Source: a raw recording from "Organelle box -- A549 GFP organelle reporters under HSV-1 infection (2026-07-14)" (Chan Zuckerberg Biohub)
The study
Live A549 human lung adenocarcinoma cells, each well carrying one of six GFP-tagged markers, were left uninfected or infected with mCherry-tagged herpes simplex virus 1 (HSV-1) at MOI 3 and imaged every 3 h on a spinning-disk confocal.

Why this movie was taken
It is one of 32 infected fields (wells C4, D4) filmed with this marker, alongside 18 uninfected fields (A4, B4), to build a collection for comparing organelles with and without infection. Nobody chose it for what it shows. Well C4, infected. Top left: GFP-MAP1LC3B, an autophagosome marker (maximum projection, which may not span the cells' whole depth). Top right: label-free phase, one plane. Bottom left: viral mCherry, which fills infected cells, one plane. Bottom right: Hoechst (DNA), one plane. Six frames, at 0, 3, 6, 9, 12 and 15 h after virus was added; 0.351 µm per pixel. Fluorescence is reduced in size, with fixed contrast and gamma 0.7; bright parts can saturate. Bleaching, drift and focus are uncorrected. Cells can move, divide or detach unseen between frames.

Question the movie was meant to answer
Do the GFP-MAP1LC3B signal, cell shape, nuclear DNA stain and viral mCherry change over 15 h after virus addition, and if so when and in which cells?

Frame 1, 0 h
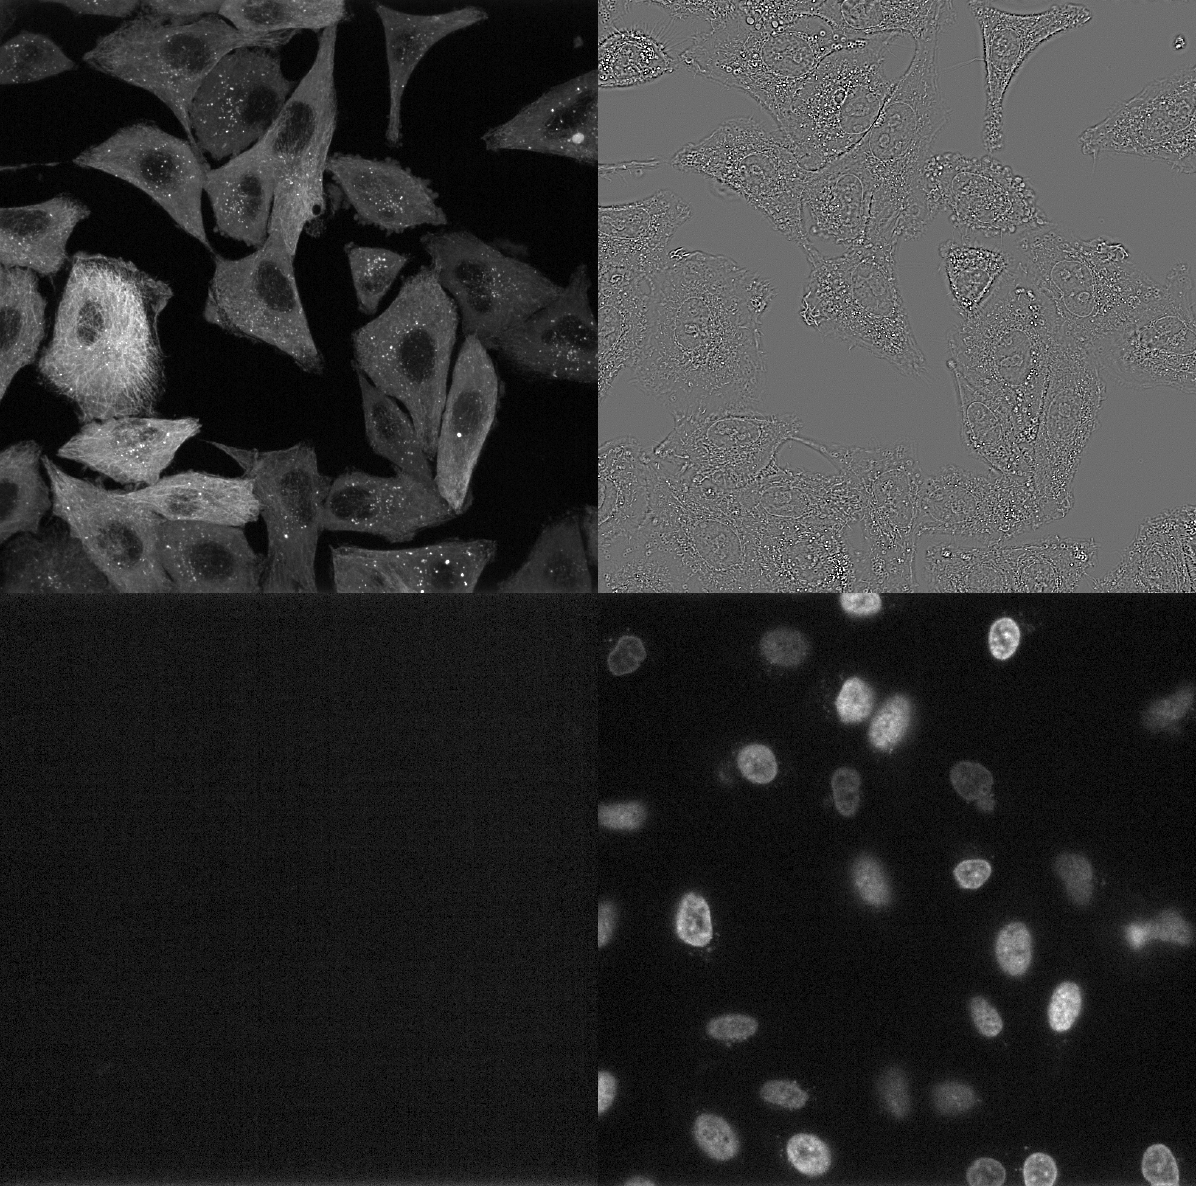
These A549 lung carcinoma cells are running ordinary baseline autophagy, with no sign yet of viral gene expression. LC3B normally sits in a soluble cytosolic pool; when a cell builds an autophagosome, LC3B is attached to lipid and anchored in its membrane, so the diffuse GFP marker gathers into puncta. Both pools are visible: a cytoplasmic haze surrounds darker nuclei, and most cells carry scattered puncta, often clustered beside the nucleus. The brightest cells also show a fine filament network, probably LC3B bound to microtubules, since it was first identified as a microtubule-associated protein. Brightness differs widely between neighbours, most likely through unequal expression. A few large, bright spots could be enlarged autophagic vesicles or marker aggregates. Puncta count reflects the balance of formation and clearance, so it does not measure flux.

The cells are spread and attached, some elongated or in small groups, and their nuclei are mostly smooth ovals with textured interphase DNA. The mCherry panel is blank, as expected before infected cells make viral protein. In other work, HSV-1 ICP34.5 binds Beclin 1 and restrains autophagy while the virus remodels the nucleus and rounds cells, so infection here could raise, lower or redistribute LC3B.

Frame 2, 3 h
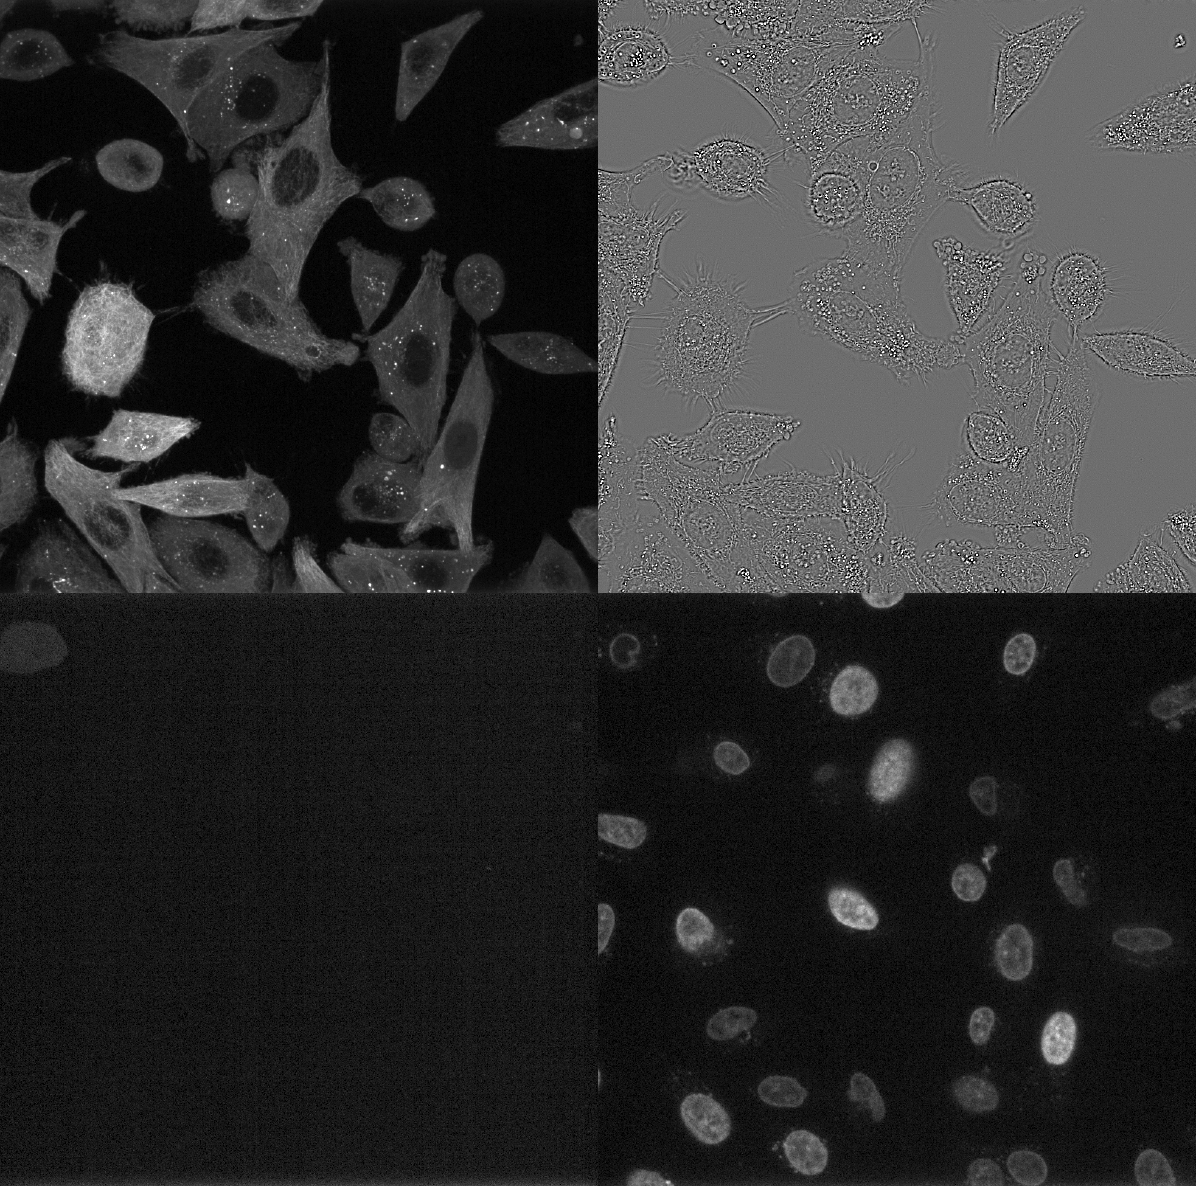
Viral gene expression has become detectable in one cell: the cell at the upper-left edge of the field now carries a faint, cell-filling mCherry signal. Its DNA stain has drawn into a smaller rim around a darker interior. Viral remodelling of the nucleus could do this, although a single plane can't exclude a focus effect.

The bigger change is in cell shape, and it comes before the reporter. Many mCherry-negative cells have pulled in or rounded up, some trailing thin retraction fibres, and the bright filament-rich cell has also contracted. The area covered by cells drops from 58% to 47% of the field with no loss of nuclei, whereas cells in two uninfected fields spread over the same 3 h. Ordinary handling shared by all wells is therefore an unlikely cause. No nucleus shows mitotic chromosomes, so division is unlikely too. Incoming virion proteins, immediate-early gene products or another component of the inoculum probably loosen adhesion or tighten actomyosin.

LC3B puncta thin out, by about a third across the field, while the filament network persists. One rounded cell has lost nearly all its puncta, but others keep many. Uninfected fields also lose some, roughly 10–20%, so part of this fall is not viral. Concentration of cytoplasm in rounder cells could mask more.

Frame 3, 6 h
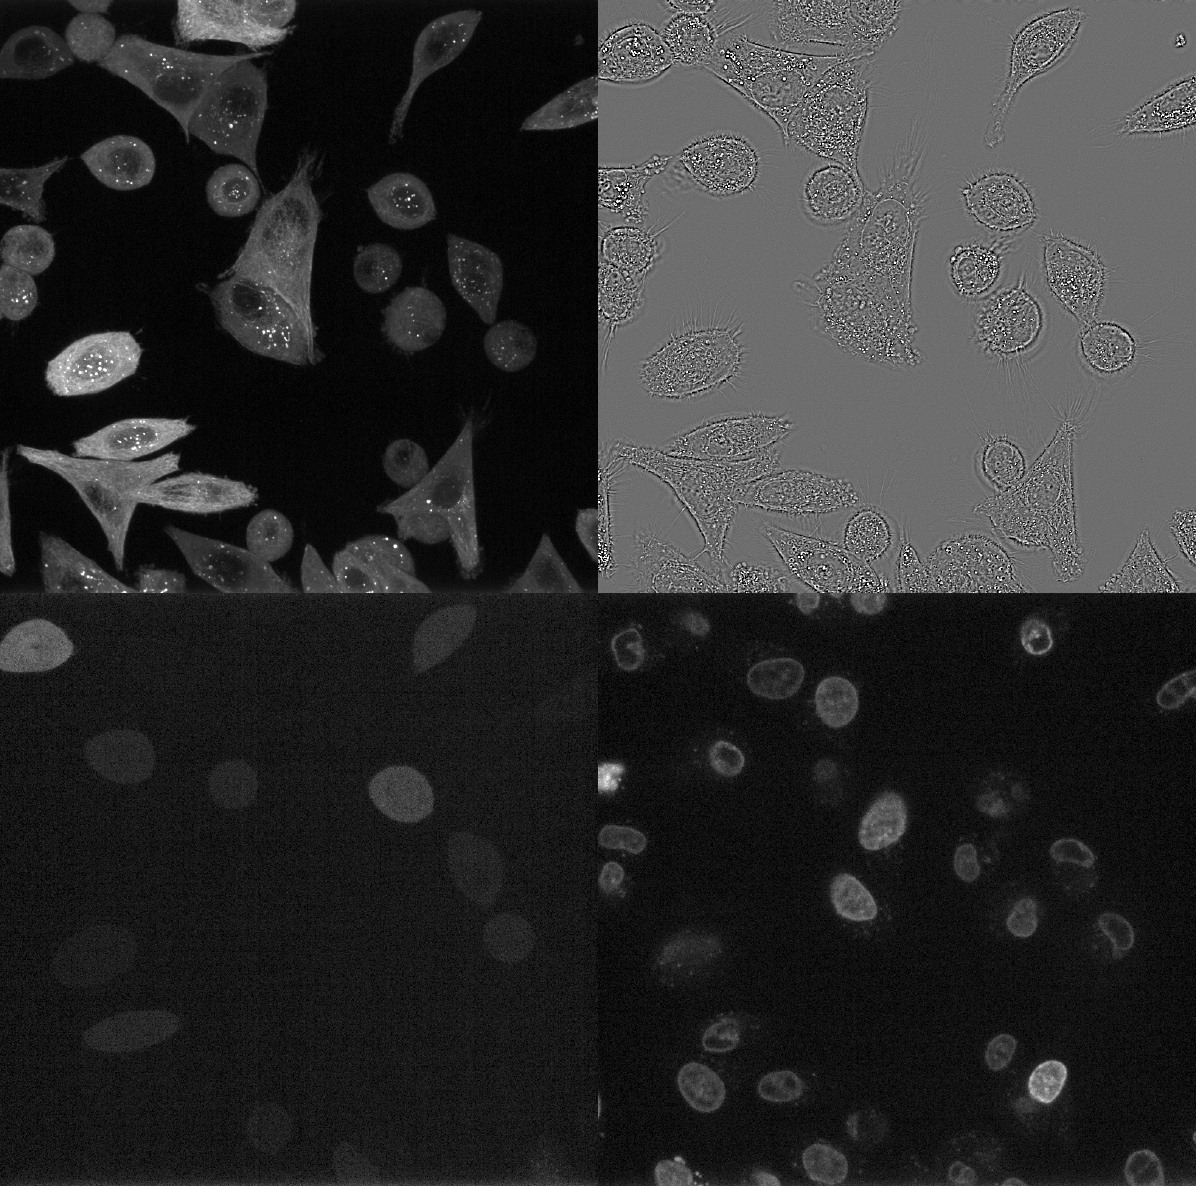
Viral gene expression has spread from one cell to about thirteen, two of them at the edge and barely above background; it is brightest in the first positive cell and in a compact cell right of centre. In many positive cells the DNA stain is now a thin rim around a dim interior, as expected if viral replication compartments are expanding and pushing host chromatin to the nuclear edge; a few nuclei are too blurred to judge. Spread, mCherry-negative cells mostly keep filled, textured nuclei.

The whole population has contracted further: cells now cover about a third of the field, down from nearly half at 3 h, though the number of nuclei has not fallen. Many of the rounded cells are still mCherry-negative. Uninfected fields keep spreading over this interval, so the contraction belongs to the infected wells and runs ahead of detectable reporter.

The bright filament-rich cell and a neighbouring spindle cell, both now faintly positive, have replaced much of their LC3B network with diffuse marker and coarse puncta, while negative neighbours keep filaments. Infection may be rearranging microtubules or LC3B binding, though contraction could blur the network. The rounded cell that had lost its puncta has regained them and is now mCherry-positive, so that loss was temporary. A negative central cell has also gained bright clustered puncta. In mouse neurons, LC3 clusters likewise build up mainly in virus-antigen-negative cells, through delayed completion of autophagy [PMC6401484]; here, greater formation or slower clearance could explain it.

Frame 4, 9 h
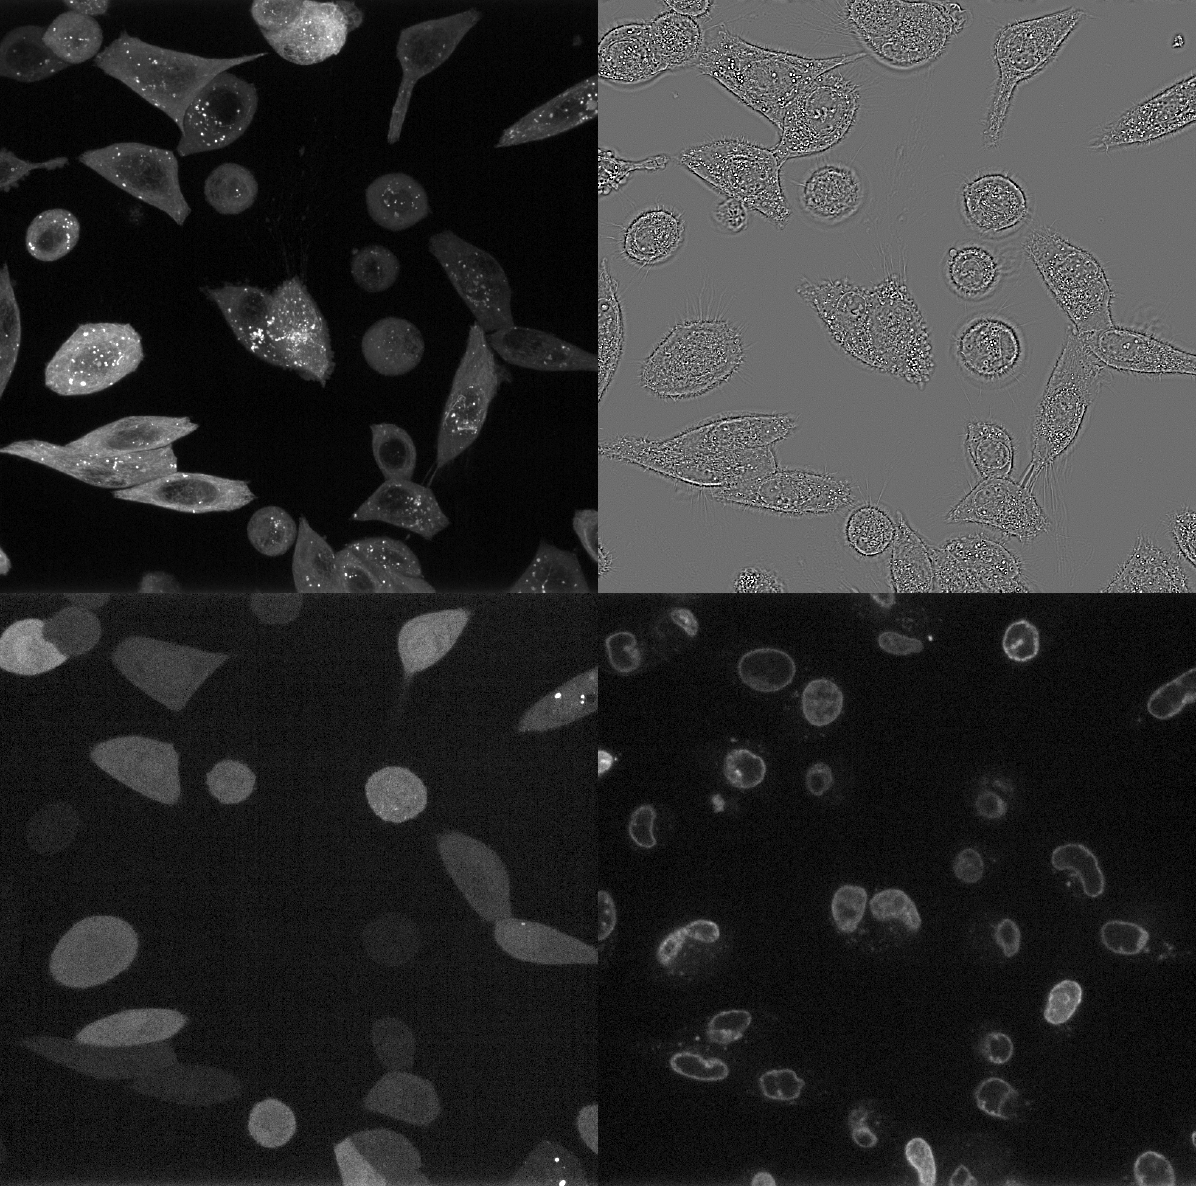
Viral gene expression has roughly doubled its reach, to about twenty-five cells, and most cells already positive at 6 h are brighter. The nuclear change tracks it: in positive nuclei the interior is now typically only about 60% as bright as the rim, against nearly 90% in negative ones. In the large spread cell at upper left, and in two of the three clustered bright cells at lower left, mCherry appears as textured nuclei become rimmed or indented, consistent with growing replication compartments. The mCherry-negative neighbour of that upper-left cell keeps a filled nucleus.

LC3B follows the reporter less closely. Both central cells, still mCherry-negative with textured nuclei, contract; one trades its filament network for dense puncta. The newly positive lower-left cells keep filaments, so my 6 h link between infection and network loss is weaker. Contraction, microtubule change or pre-reporter infection could explain it. The adjacent positive spindle cell has lost most of its coarse puncta, by clearance or reduced formation.

The general contraction is slowing, and rounding proves reversible: a compact positive cell on the left and the compact positive pair on the right have lengthened and re-spread. Two positive cells at the edge of the field carry bright mCherry spots, perhaps protein aggregates or degradative vesicles.

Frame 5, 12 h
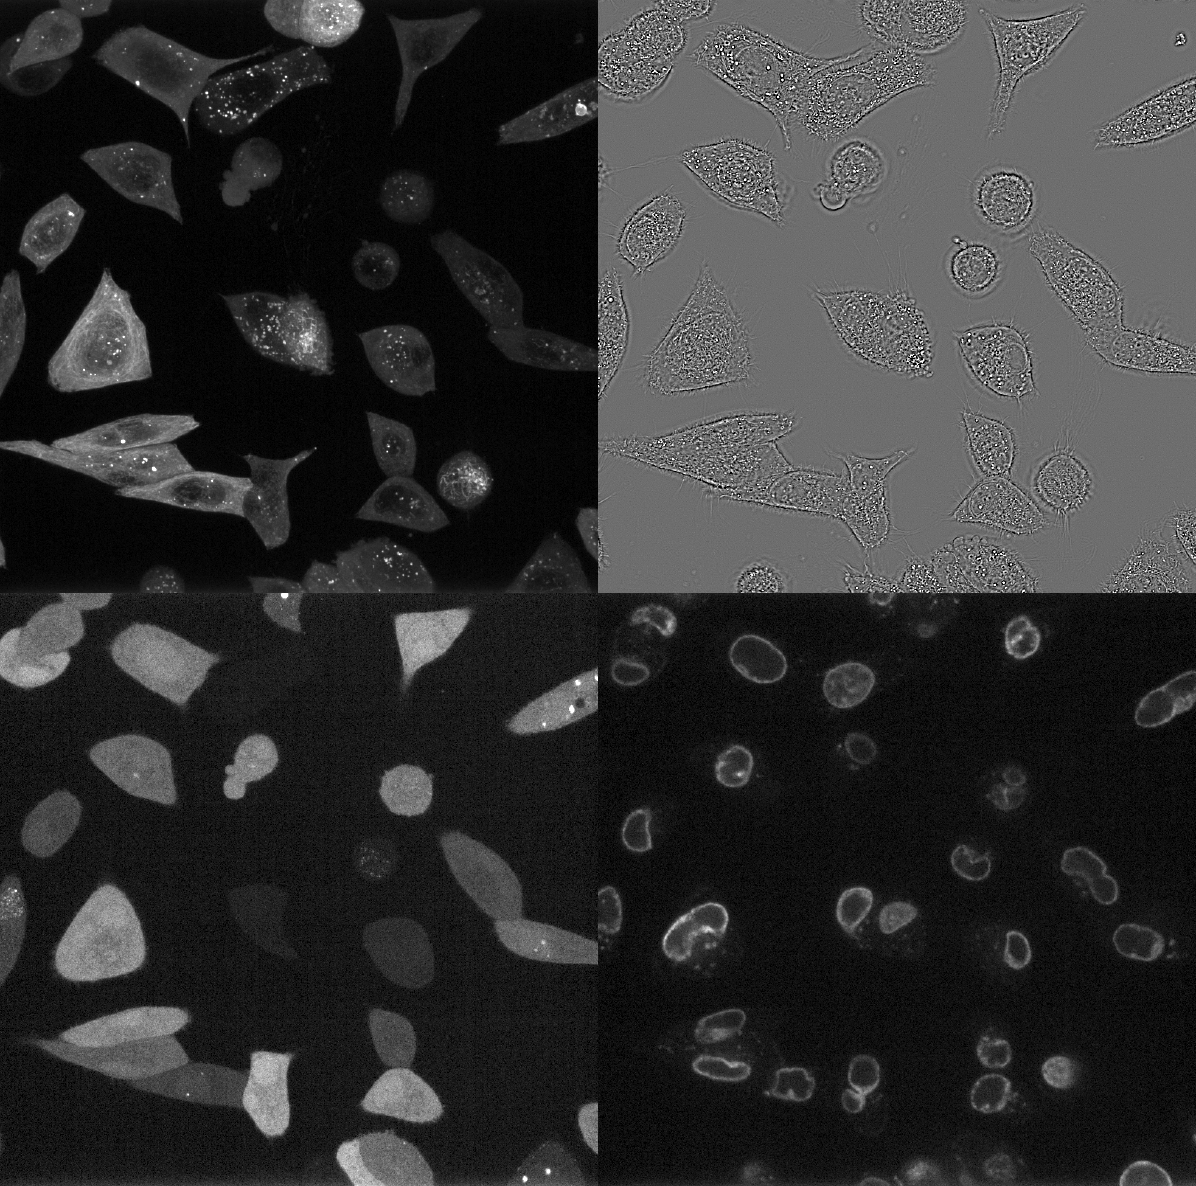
Late viral expression is now strengthening more than it is spreading: most positive cells carry brighter mCherry. One of the paired central cells turns faintly positive as its nucleus becomes rimmed, while its negative partner keeps filled DNA, again fitting growing replication compartments. The nucleus of the bright triangular cell at left also looks about a third larger; in other work, HSV-1-infected nuclei enlarge by 12 h [PMC6832731], though a change of plane could contribute here.

LC3B now shows a pattern across cells: strongly positive cells carry about half the puncta density of negative or barely positive ones. The large upper-left cell has lost nearly all of its puncta, whereas its barely positive, re-spread neighbour keeps many. Viral restraint of autophagosome formation could explain this, as could faster clearance. The triangular cell keeps its puncta, so the relation is not uniform.

That cell has re-spread and regained LC3B filaments despite brighter mCherry, so the network loss noted at 6 h was reversible and probably reflected contraction. Three other rounded positive cells re-spread, while a spindle cell right of centre rounds up without mCherry, its LC3B filaments and puncta dense. One rounded positive cell now bears large blebs, suggesting cortical detachment or early death. Granular mCherry appears in more cells, perhaps in aggregates or degradative vesicles.

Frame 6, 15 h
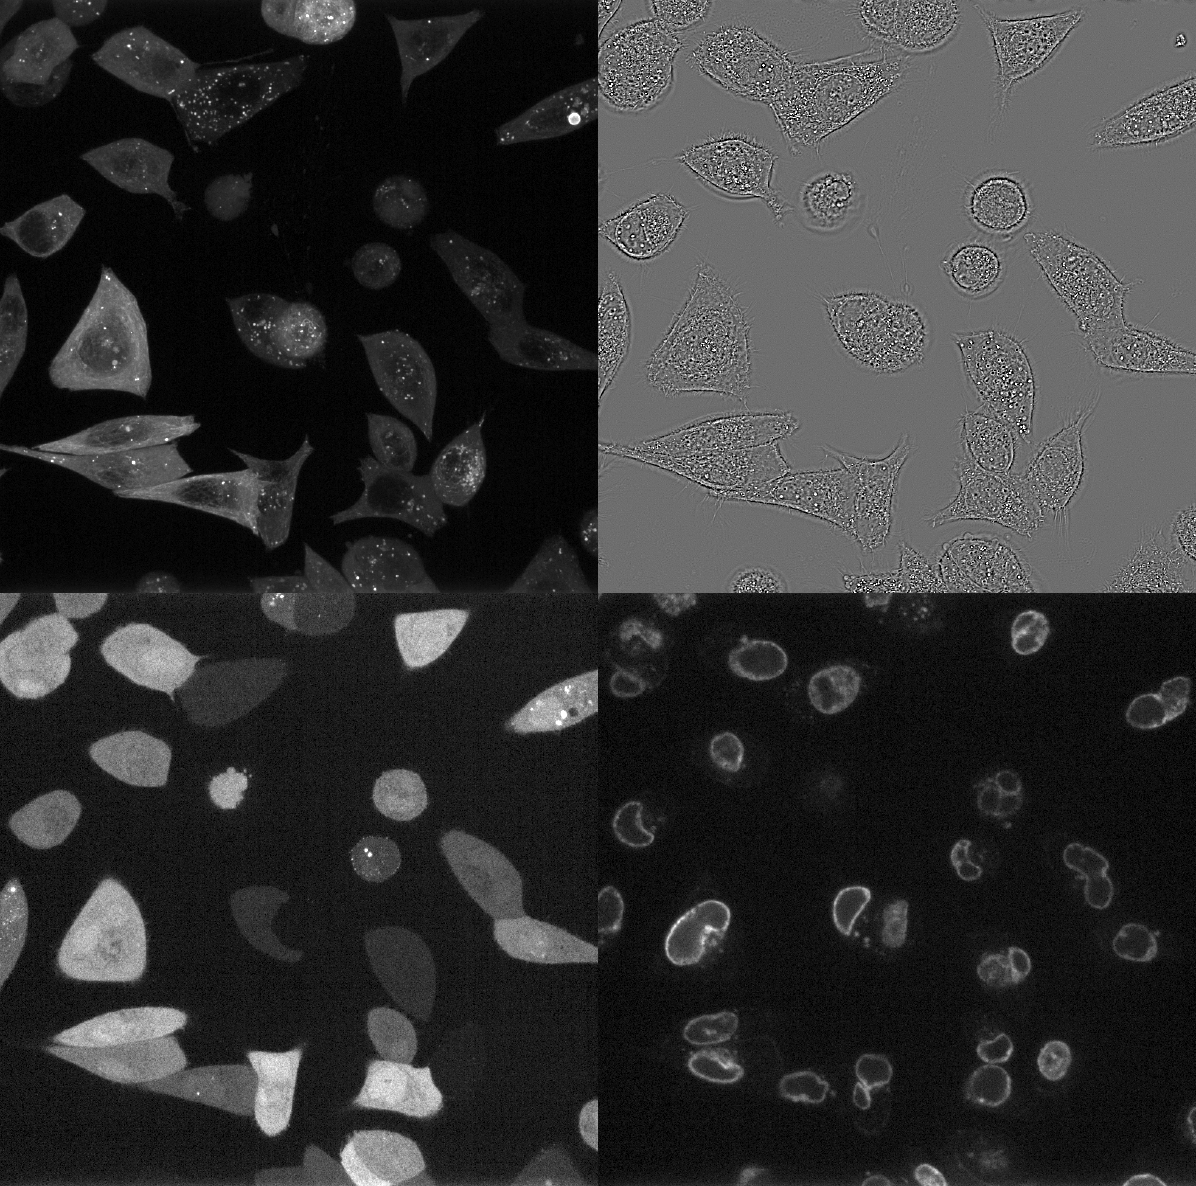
Infection now reaches almost every cell in view: the latecomers catch up, leaving one clearly mCherry-negative cell, the rounded partner in the central pair. mCherry strengthens in most positive cells, many of whose nuclei are thin rims, crescents or lobes. The spindle cell that rounded at 12 h re-spreads and gains barely detectable mCherry, and its DNA stain becomes patchier with a slightly stronger edge, supporting the idea that rounding can precede the reporter. The blebbed cell has shrunk to a ragged body with almost no DNA stain in this plane, so it is probably dying.

LC3B puncta remain sparser in the brightest mCherry cells, and the triangular cell has now lost about a third of its own. The faintly positive central cell also loses many and curves around its negative partner. The rule has exceptions: the spindle cell and the upper-left neighbour keep dense puncta, and a strongly positive cell at lower centre gains some, so high viral expression doesn't abolish them. Overall marker brightness falls about 14% since 12 h, against 3–4% in uninfected fields, perhaps because the virus shuts down host protein synthesis. At the right edge, LC3B still rings an mCherry-poor spot, perhaps a swollen vacuole carrying lipidated LC3B. Without a flux assay, formation and clearance remain inseparable.

